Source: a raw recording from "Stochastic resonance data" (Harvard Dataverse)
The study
The authors patch-clamp isolated rabbit sinoatrial node (heart pacemaker) cells in perforated-patch current clamp, inject sine-wave or noise currents of different amplitudes, and image calcium to examine the role of stochastic resonance.

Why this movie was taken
It is one of forty calcium recordings, not selected for what it shows; some may be repeat trials on one cell. No current is applied for 0-10 s (frames 1-250, its own baseline); 25 pA white-noise current is injected through the pipette for 10-20 s (frames 251-500). No drug is listed. Top: calcium indicator fluorescence (dye not recorded), grey. Bottom: same field as smoothed dF/F, black 0 to white 0.79, against each pixel's slowly varying 25th percentile; relative values only. Movement or focus shifts also appear there. The whole recording is shown: 500 frames of 40 ms, each averaging 16 camera frames (400 per second, inferred), binned 2x2, so faster events are blurred. Pixel size unknown; voltage not shown. Other cells or debris may be in view; straight steps or fine grids are probably camera artefacts.

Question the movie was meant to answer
What does the cell's calcium signal do without stimulation and during noise current, and does it differ between the two periods?

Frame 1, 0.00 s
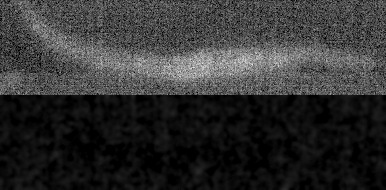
The cell is an isolated rabbit sinoatrial node myocyte, a long, thin, bent spindle whose indicator signal is strongest in the middle, probably because the cell body is thickest there, and fades along its tapering ends. Such cells normally pace themselves with two coupled oscillators. At the surface membrane, HCN channels and L- and T-type calcium channels drive slow diastolic depolarisation and then the action potential. Inside, ryanodine receptors on the sarcoplasmic reticulum release small local calcium bursts late in diastole; the sodium-calcium exchanger extrudes that calcium and carries inward current, pushing the membrane toward threshold. The action potential then triggers release throughout the cell, and SERCA refills the store. Some isolated cells do not fire, and in them these releases stay small and poorly synchronised. The experiment asks whether noise current, starting at 10 s, changes this calcium activity, perhaps by lifting a subthreshold membrane across threshold.

No current is being injected yet, and the cell's cytosolic calcium is at its low level: the dF/F map is nearly black along the whole cell, with only faint mottling that matches the empty bath. One frame cannot tell a dormant cell from one caught between beats; the coming seconds should.

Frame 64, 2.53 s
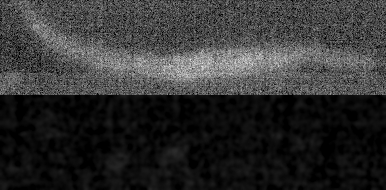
The cell is not beating, but its sarcoplasmic reticulum is releasing calcium in small, scattered bursts. No cell-wide rise occurs in these 2.5 s.

The clearest burst comes first: at 0.52-0.56 s separate patches light together on both sides of the cell body and, most strongly, near the straighter arm's thin end, and only traces remain one frame later. Single patches follow: the curved-arm side of the body at 0.84 s, gone by 1.28 s; that site again with the thin end around 1.9 s; the curved arm at 2.08 s; and two now, one close to the 2.08 s site. Most barely exceed the background mottling, but their position on the cell and their return to the same places favour local ryanodine-receptor releases over noise.

Each stays confined, probably because too few neighbouring release sites are primed to carry it on. Even three sites firing together at 0.56 s did not start a beat, so the exchanger current they produce was probably too small or too brief to bring the membrane to threshold, though voltage is not shown.

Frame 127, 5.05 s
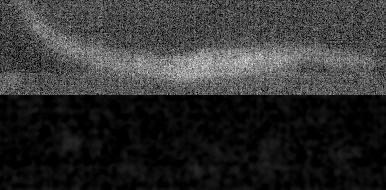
The cell still does not beat, and its sarcoplasmic reticulum keeps releasing calcium locally; this stretch strengthens that reading. A site on the curved-arm side of the cell body fires repeatedly, at 2.65, 3.09, 3.65 and 4.49 s. Such recurrence, at gaps of about 0.4-0.8 s, suggests a cluster of ryanodine receptors that fires, recovers as SERCA refills the local store, and fires again.

Other regions join in. At 2.97 s a patch rises on the edge of the body toward the straighter arm; at 3.13 s patches light on both sides of the body and near the thin end; and at 3.49 s a stronger one appears at the inner curved arm. The outer part of the curved arm fires at 3.37, 3.77, 4.57 and 5.05 s, several times in nearly the same place. None of these spreads to the whole cell.

Different regions thus release mostly out of step, with occasional overlap. With no current yet injected, these are spontaneous. If each drives a little inward exchanger current, the contributions probably arrive too scattered in time to reach threshold.

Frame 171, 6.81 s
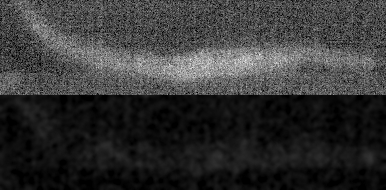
The whole cell now shows a weak calcium rise: at 6.81 s faintly raised dF/F traces the cell from the curved arm to the far end of the straighter one. That extent suggests an action potential opening L-type channels and triggering release throughout the cell. No larger transient precedes it, so it is not the tail of a beat; it is either an onset or a small response, and a slight lift in the bath signal calls for caution.

Before it, local release continued. A stretch of the curved arm lit at 5.09 s; a patch on the curved-arm side of the cell body followed at 5.33 s, gone by 5.65 s; and a nearby one appeared at 6.53 s, alongside a fainter patch toward the straighter arm. At 6.69 s, about 0.12 s before the rise, the cell body and the straighter arm's thin end were weakly active together. That timing fits exchanger current helping reach threshold, but similar overlaps earlier, at 0.56 and 3.13 s, led to nothing, so the order alone does not prove it. No current is injected yet, so if this is a beat, my "not beating" reading should become "beating rarely".

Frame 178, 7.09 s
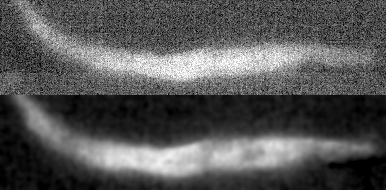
The cell fires a full beat, without injected current. Calcium rises along its whole length between 6.81 and 6.85 s, climbs steeply by 6.89 s, is highest around 6.97-7.01 s and is falling by 7.09 s. All parts of the cell reach half their peak within about 10 ms of one another, well under one 40 ms frame, which fits an action potential opening L-type channels and triggering ryanodine receptors throughout, rather than a slow calcium wave. The weak rise at 6.81 s was therefore its onset, and "not beating" becomes "beating, but rarely".

The straighter arm's thin end rises with the rest but dims first, about 50 ms ahead, perhaps because its high surface-to-volume ratio speeds exchanger extrusion. The tip is also pulled sideways, farthest at about 7.09 s, leaving a dark strip beside it; this contraction follows the calcium peak by about 0.1 s, as expected if calcium must first act on the myofilaments. A dimmer patch emerges inside the cell body by 6.97 s and persists, possibly an organelle-rich zone or other structure with a smaller calcium rise, although movement could also produce it. SERCA and the exchanger are probably now clearing the cytosol.

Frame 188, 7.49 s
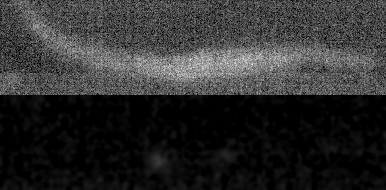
The cell clears the beat's calcium and soon resumes local release. Most of the fall comes by 7.17 s, only a weak cell-wide signal remains at 7.21 s, and by 7.37 s nearly the whole cell is back to its low level. SERCA and the exchanger are probably doing this together. The thin tip, still displaced at 7.13 s, is nearly back in place by 7.21-7.25 s, so the cell relaxes as its calcium falls.

A compact, roughly oval region in the straighter-arm side of the cell body clears far more slowly, standing out at 7.17 s and still faint at 7.41-7.49 s. This may be the nucleus: in rat ventricular myocytes nuclear calcium rises with a delay and decays more slowly, because SERCA and the exchanger are less available there (PMC6373492). It lies beside, not clearly on, the earlier dim patch, so that link remains uncertain; prolonged local release is an alternative.

At 7.49 s a new patch appears on the curved-arm side of the cell body, at a site that fired repeatedly before the beat. It is probably a spontaneous release, suggesting that the store there has partly refilled within half a second of the peak.

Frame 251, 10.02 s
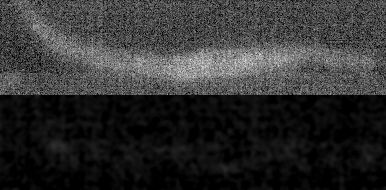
The cell goes on releasing calcium locally after its beat, and does not beat again before the unstimulated period ends. Within 0.2 s of the 7.49 s release, the curved arm fires at 7.58 s and the straighter arm's thin tip at 7.65 s. Further bursts come around 8.02 s, at 8.54-8.62 s, at 8.90 s and around 9.3 s, with short quiet spells between them, such as 8.34 and 8.74 s. Recovery after the beat is therefore general and quick: SERCA has probably refilled much of the store, and ryanodine receptors have regained their readiness, within half a second.

The burst at 8.54-8.62 s is the largest, with the curved arm, the cell body and the thin end active almost together, yet most of the straighter-arm side of the body stays dark and no beat follows. Weaker patches along the curved arm and cell body remain at 9.62 and 10.02 s; the bath lifts too, so their diffuse part is uncertain. The slow-clearing oval region has returned to its low level.

This leaves one beat in the whole 10 s baseline. Noise current is only just starting, too recently to judge its effect.

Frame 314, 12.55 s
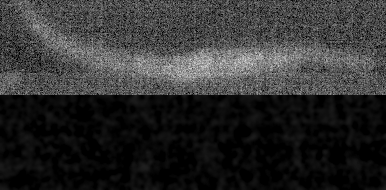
Within about 0.6 s of the noise current starting, the cell begins to show brief, weak calcium rises along almost its whole length, something the baseline did not show outside its beat. After only local release at 10.3 s, such rises come at 10.62, 11.10, about 11.6, 12.06-12.10 and 12.34-12.42 s. Each lasts only a few frames and averages about 0.03-0.04 dF/F over the cell, less than a tenth of the beat's peak, and no beat occurs. Between them the cell falls back to local release (10.86 s, near the body and thin end) or near silence (10.42, 12.55 s).

Within each rise some sites stand out, often the curved-arm side of the cell body and the straighter arm's thin end; at 12.10 s the thin end is strongest. The repeated clusters there suggest ryanodine receptors that recover and refire.

Distant regions brightening within a frame or two suggest a signal shared through the membrane: noise current probably depolarises the whole cell briefly, letting in calcium that primes or triggers release sites without reaching the action-potential threshold. The bath does not rise in step, so a brightness change is unlikely. Spontaneous synchronisation remains possible, and voltage is not shown.

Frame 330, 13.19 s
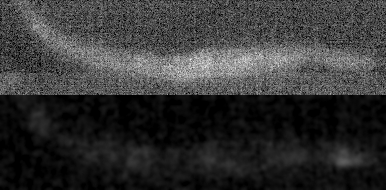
The cell continues its series of brief, widespread calcium rises, and by 13.19 s it may be starting its second beat. It is quiet at 12.55-12.67 s. At 12.75 s patches light along the curved arm and through the cell body, with a fainter one toward the straighter arm's tip. Most have faded by 12.87 s, and nothing stands out at 12.99 s. This brief episode was probably partly synchronised ryanodine-receptor release that failed to recruit the whole cell.

Release returns at 13.07 s near the cell body and tip. At 13.11 s it forms two broad patches, one on each side of the body, and by 13.15-13.19 s weak signal spans the cell, strongest near the thin end. Local release thus comes first and the cell-wide rise follows, as expected if exchanger current from those patches adds to the injected noise and lets a little calcium in everywhere. This could be an action potential's onset or another failed episode. The repetition since the current began favours a role for the noise, without proving it.

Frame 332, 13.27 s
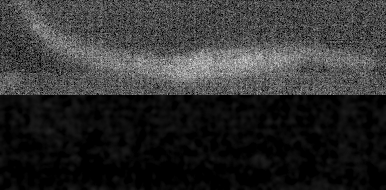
The cell does not beat here: the weak cell-wide signal at 13.19 s dies away instead of climbing, so of the two options I left open, the failed episode is right and one observed beat remains the count. The first beat steepened within about 80 ms of its onset. Here the signal is already fading by 13.23 s, with only the release near the straighter arm's thin end still distinct, and by 13.27 s nothing on the cell stands out.

The ryanodine receptors near that end probably released most strongly, and their calcium was then diluted by diffusion and removed by SERCA and the exchanger. The diffuse signal along the rest of the cell vanishes faster than the beat's calcium cleared, which fits small, brief calcium entry or release.

The widespread episodes since 10.62 s have followed one another at about 0.3-0.5 s. Stores may be recharging and releasing partly in step, or the membrane may be swinging toward threshold and back; the gaps are too uneven to call a fixed rhythm.

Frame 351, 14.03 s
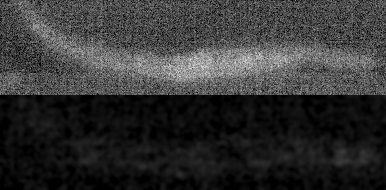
The cell returns to scattered local release, then shows another weak cell-wide calcium rise that could be a beat's onset or a further failed episode. Nothing stands out at 13.39 s. At 13.51 s a patch lights partway along the curved arm, with a small spot on the straighter arm; by 13.63-13.79 s fainter patches sit on the curved arm. One at the curved-arm side of the cell body at 13.79 s is followed at 13.91 s by a broader, brighter patch beside it, perhaps because released calcium recruited neighbouring ryanodine receptors. At 13.99 s the straighter arm's thin end starts to brighten.

By 14.03 s the 13.91 s patch no longer stands out, and weak signal spans the cell, strongest near that thin end. The jump to a distant end suggests a membrane event admitting calcium everywhere rather than spread from the patch, but the bath lifts too. The 13.19 s episode looked similar and failed, so only a steep climb would establish a beat. No widespread rise came in the 0.84 s between them, so the earlier spacing of 0.3-0.5 s is not a steady rhythm.

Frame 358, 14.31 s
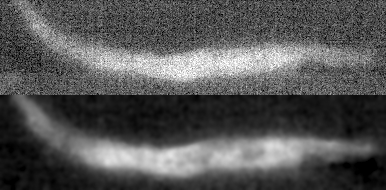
The cell fires its second observed beat, so the weak signal at 14.03 s was its onset rather than another failed episode. Calcium jumps along the whole length by 14.07 s, is highest around 14.19-14.23 s and falls clearly by 14.31 s. All regions reach half their peak within about 12 ms, with no front travelling from the 13.91 s patch, so this again fits an action potential opening L-type channels and triggering ryanodine receptors throughout.

The straighter arm's thin end again fades first, about 40-50 ms before the cell body, although its rise leads by no more than a fraction of a frame. At 14.07 s part of the cell body's edge is slightly ahead of its interior, as expected if calcium entry and release begin near the membrane. A dim patch reappears in the straighter-arm side by 14.11 s and persists; its return across beats favours an organelle-rich zone or other fixed structure over chance movement. The thin tip is again pulled sideways by 14.31 s, about 0.1 s after the calcium peak, which suggests contraction.

The observed onsets lie about 7.2 s apart. One beat during noise and one without cannot show that the current triggered this one.

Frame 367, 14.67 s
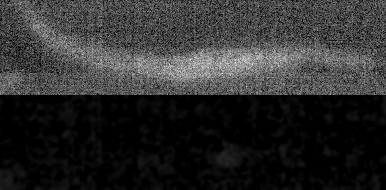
The cell clears its second beat much as it did the first. Calcium falls steeply between 14.31 and 14.43 s, leaving only a weak trace along the cell, and by 14.55 s most of it is back at its low level, probably through SERCA and the exchanger. The dark strip beside the tip is gone by 14.43 s, fitting relaxation.

The oval region in the straighter-arm side of the cell body again lags, fading through 14.51-14.59 s and barely visible at 14.67 s. Its return after both beats favours a fixed structure, perhaps the nucleus, over chance prolonged release. The dim patch lies next to it, farther along the arm, and does not lag, so I now think an organelle-rich zone explains that patch better than a nucleus.

At 14.59 s a compact spot lights on the curved-arm side of the cell body and is gone by 14.67 s, probably a ryanodine-receptor release. A similar one followed the unstimulated beat, so early local recovery does not require noise current.

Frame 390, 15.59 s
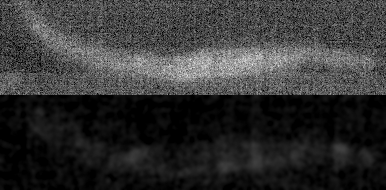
The cell keeps releasing calcium locally after its second beat, then shows another weak cell-wide rise that could be a beat's onset or a failed episode. At 14.75 s a patch lights on the curved arm, with a smaller one at the straighter arm's tip; at 14.83 s two patches light on the curved arm, one midway along it and one nearer the cell body, and by 14.99 s only a faint smear remains near the latter. At 15.15 s a bright, compact release appears near the straighter arm's thin end, a repeatedly active site, and is gone by 15.27 s, when patches return along the curved arm. Ryanodine-receptor clusters thus still fire out of step, and the store has probably partly refilled, about as quickly as after the unstimulated beat.

Very little remains at 15.43 s, yet by 15.59 s signal spans the cell, strongest near the thin end and on the curved-arm side of the body. Distant sites rising together suggest shared membrane depolarisation, perhaps helped by noise current or exchanger current. If this climbs, the beat interval shortens to about 1.6 s.

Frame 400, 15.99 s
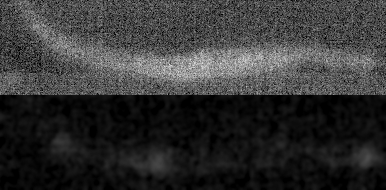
The cell again fails to beat: its widespread calcium rise peaks at 15.63 s, when nearly the whole cell is raised, then collapses instead of climbing. This is the strongest failed rise so far, about a seventh of a beat's peak. The count stays at two, and the 1.6 s interval I raised does not occur. At 15.67 s patches on the curved arm, at the cell body and near the straighter arm's thin end still stand out from a fading diffuse signal. Only a trace remains at 15.71 s, and nothing at 15.79-15.87 s. The near-uniform rise suggests a larger subthreshold depolarisation, or an abortive action potential, that admitted calcium everywhere but recruited few ryanodine receptors; voltage would be needed to tell.

By 15.99 s three separated regions release together above a faint signal along the cell: the outer curved arm, the cell-body site seen at 15.67 s, and the thin end. That site thus refires within about 0.3 s, suggesting that a small release leaves enough stored calcium for quick recovery. Partial synchrony recurs after roughly 0.4 s, within the spacing seen at 10.6-13.2 s, but the pattern is not constant, and a noise-current effect remains unproven.

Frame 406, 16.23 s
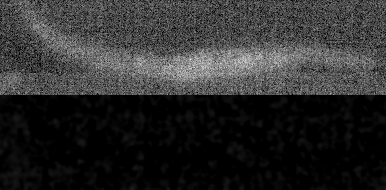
The cell's partly synchronised release fails again to become a beat, and the cell falls quiet along its whole length. The regions shut down at different times: at 16.03 s the outer curved arm and thin end are already fading, while the cell-body site persists and a weaker patch appears farther along the body toward the straighter arm. By 16.07 s only a faint patch midway along the curved arm remains, and from 16.11 to 16.23 s nothing stands out. The brief extra patches could be neighbouring clusters recruited by released calcium, or independent releases.

Each release probably ends as its local store empties and its ryanodine receptors close, with SERCA, the exchanger and diffusion clearing the calcium. Sites that fired nearly together may then recover together, giving a shared pause, although about 0.12 s of silence could be chance, or the injected noise could have briefly swung the membrane negative. The count stays at two beats, and noise current has not kept release continuous.

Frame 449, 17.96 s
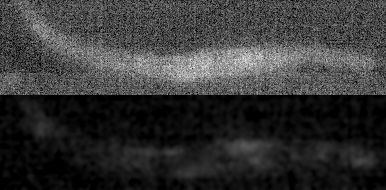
The cell spends about 1.5 s between local release, partial synchrony and silence, then shows a weak, widespread calcium rise that may be the start of a third beat. At 16.51 s a diffuse patch lights on the curved arm, probably a local ryanodine-receptor release. Several regions are active together at 16.87-16.91 s, at 17.31 s and at 17.43-17.47 s, weaker and less complete than the rises of 10.6-13.2 s and 15.63 s. Between them, at 16.79, 17.07 and 17.68 s, little or nothing stands out. Noise current therefore does not keep release continuous, but brief, partly synchronised episodes keep returning.

At 17.92 s patches light on the curved arm and in the straighter-arm side of the body, and by 17.96 s the outer curved arm, the cell body and the straighter arm's thin end are raised together, most strongly along one edge of the body's straighter-arm side. Local release just before a widespread rise fits exchanger current helping the membrane toward threshold. Onset or another failed, partly synchronised release both remain possible. If calcium climbs, the interval since the last onset is about 3.9 s, against 7.2 s before.

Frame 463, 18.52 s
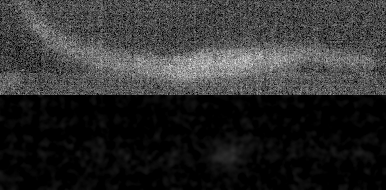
The cell fires its third observed beat, so the weak rise at 17.96 s was its onset. This onset is slower than in the earlier beats: calcium is still modest at 18.00 s, high along the whole length by 18.04 s, strongest at 18.16 s, mostly gone by 18.32 s and near its low level by 18.44 s. A slower foot fits a membrane that crept to threshold while release sites were already active. Again no front travels along the cell, as expected for an action potential triggering release throughout.

Both thin ends clear early, while the curved-arm side of the cell body holds calcium longest among the main regions. It is not the thickest part, so slow extrusion from a large volume does not explain this; weaker uptake or longer release there might. The oval region in the straighter-arm side lags the nearby edges at 18.04 s, yet remains faintly raised at 18.44-18.52 s. Slow filling and slow clearing strengthen the nucleus reading, and the dim patch again lies beside it.

The onset interval is 3.9 s, against 7.2 s before. Two observed beats during noise against one at baseline fits facilitation, but is too few to separate it from irregular spontaneous firing.

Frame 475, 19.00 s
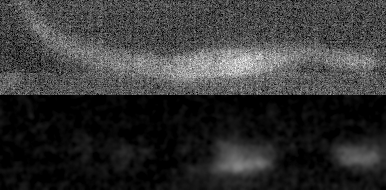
Within about half a second of its third beat's peak, the cell resumes local release, and this time the releases spread. At 18.68 s patches light midway along the curved arm and at the curved-arm side of the cell body. The arm's signal then enlarges and shifts outward at 18.76 and 18.84 s, and is nearly gone by 18.92 s. This fits a short calcium wave, with each ryanodine-receptor cluster triggering its neighbours while the sites behind recover.

At 18.92 s release starts in the straighter-arm side of the body and at the thin end. By 19.00 s it broadens across the body and extends from the tip toward it, among the strongest activity seen outside beats. The slow-clearing region had faded first, so this is new release.

The curved arm remains low and a gap separates the two sites, so this is not yet a beat. Their near-simultaneous start could reflect shared depolarisation or chance. Their exchanger current could promote a beat, but a role for noise remains unproven.

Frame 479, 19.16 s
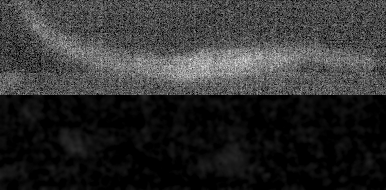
The cell does not turn this strong double release into a beat, so the observed count stays at three. By 19.04 s the thin end's tip is fading while its brightest signal sits farther inward. The body's signal dims and widens, reaching weakly toward the curved arm, where separate faint patches appear by 19.04-19.08 s. This fits a short wave that recruits a few neighbouring ryanodine-receptor clusters and then stalls, probably because their stores and receptors had not fully recovered about 0.9 s after the last beat's peak. Diffusion of calcium already released could also explain the widening.

The thin end is nearly clear by 19.08 s, but a compact patch in the cell body lingers at 19.12 s and is barely visible at 19.16 s. It seems to lie in or near the slow-clearing region, which would fit calcium entering a nucleus and leaving late.

At 19.16 s a new, weak patch lights on the outer curved arm, probably another local release. Even large releases during noise current therefore do not guarantee a beat.

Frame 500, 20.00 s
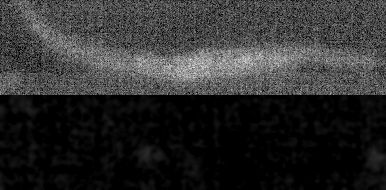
The cell ends the recording with local release and no fourth beat. The 19.16 s patch on the curved arm is gone by 19.32 s, while a small patch persists in the cell body. A weak release appears partway along the straighter arm by 19.56 s, and nothing stands out at 19.72 s. At 19.88-19.92 s several patches light together, from the inner curved arm through the cell body, strongest at the body's curved-arm side and with the thin end dark. By 20.00 s only one remains near that side, as a faint patch appears at the thin tip. Ryanodine-receptor clusters have probably recovered enough to fire in near-synchrony, but not to ignite the cell.

Overall, the cell beats once without current and twice during noise, with local release in both periods. The clearer difference lies below the beats: brief weak rises along nearly the whole cell occurred about eight times during noise and not once in baseline outside the beat. Noise probably helps distant release sites act together through the membrane, and may have helped an already excitable cell reach threshold, but a single trial with so few beats cannot separate that from irregular spontaneous firing.

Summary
In this recording the rabbit sinoatrial cell behaves as an excitable but rarely beating pacemaker. Clusters of ryanodine receptors release calcium locally; exchanger current from these releases can help bring the membrane to threshold, and an action potential then triggers release throughout the cell. Voltage was not shown, so action potentials are inferred from calcium rises that reach half their peak along the whole cell within about 15 ms.

Without current, local releases came and went from 0.52 s, often from the same sites. One beat began at 6.81 s, peaked around 7.0 s and had largely cleared by 7.37 s, probably through SERCA and the exchanger. Local release was visible again at 7.49 s and kept recurring, most strongly at 8.54-8.62 s.

From about 0.6 s after the noise current began, brief weak rises spanned nearly the whole cell at 10.62, 11.10, 11.6, 12.1, 12.4, 13.19, 15.63 and 15.99 s, with less complete ones at 12.75, 16.9 and 17.5 s. All of these collapsed. Beats began at about 14.03 and 17.96 s. After the third beat, release spread over short distances at 18.68-19.04 s but stalled. The recording ended with local release only.

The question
The movie answers this partly. Without stimulation, the cell shows scattered local releases (for example 0.56, 4.49 and 8.58 s) and one beat (6.81-7.37 s). During noise current it shows similar releases, two beats (14.03-14.55 and 17.96-18.44 s) and repeated failed widespread rises. Beat number differs, one against two, which is too few to exclude irregular spontaneous firing. The synchrony of small signals differs more clearly: outside the beats, rises covering at least five of six lengths of the cell occurred about eight times during noise and never in baseline, counted over every frame, and the bath showed no matching change. This fits noise current repeatedly depolarising the whole membrane below threshold. Noise does not keep release continuous (16.11-16.23 s) or impose a fixed rhythm. Another recording (610) appears to show the same cell beating about every 0.57 s without current, so rare beating is a state the cell was in here, not a fixed trait. Facilitation of beats is possible but unproven; voltage and repeated trials are needed.

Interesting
1. Widespread weak rises usually fail (13.19, 15.63 s) and sometimes become beats (14.03, 17.96 s). Shared subthreshold depolarisation might synchronise distant release sites, or their stores might recover together. In dormant guinea pig sinoatrial cells, local releases are small and disorganised and become synchronised as firing returns under β-adrenergic or cAMP stimulation (PMC8063038). Confidence is high that the rises are real and concentrated in the noise period, moderate for a membrane cause. Simultaneous voltage recording, then voltage clamp to remove voltage swings, would separate these.

2. An oval region in the straighter-arm side of the body clears late after all three beats (7.41, 14.59, 18.44 s) and fills a little more slowly than its surroundings. It may be a nucleus that integrates beat calcium; nuclear transients in rat ventricular myocytes are similarly delayed and slow to decay (PMC6373492). Confidence is high that the lag recurs in one place, moderate for a nucleus. A nuclear dye and nucleus-targeted indicator would test this.

3. The straighter arm's thin end often releases locally and fades about 40-60 ms before the cell body after each beat, while rising with the rest. High surface-to-volume ratio could speed extrusion there. The tip also moves as the cell contracts, but the early fade remains when signal is summed across the tip's movement. Confidence is moderate. Testing needs contraction block, ratiometric imaging and exchanger staining.

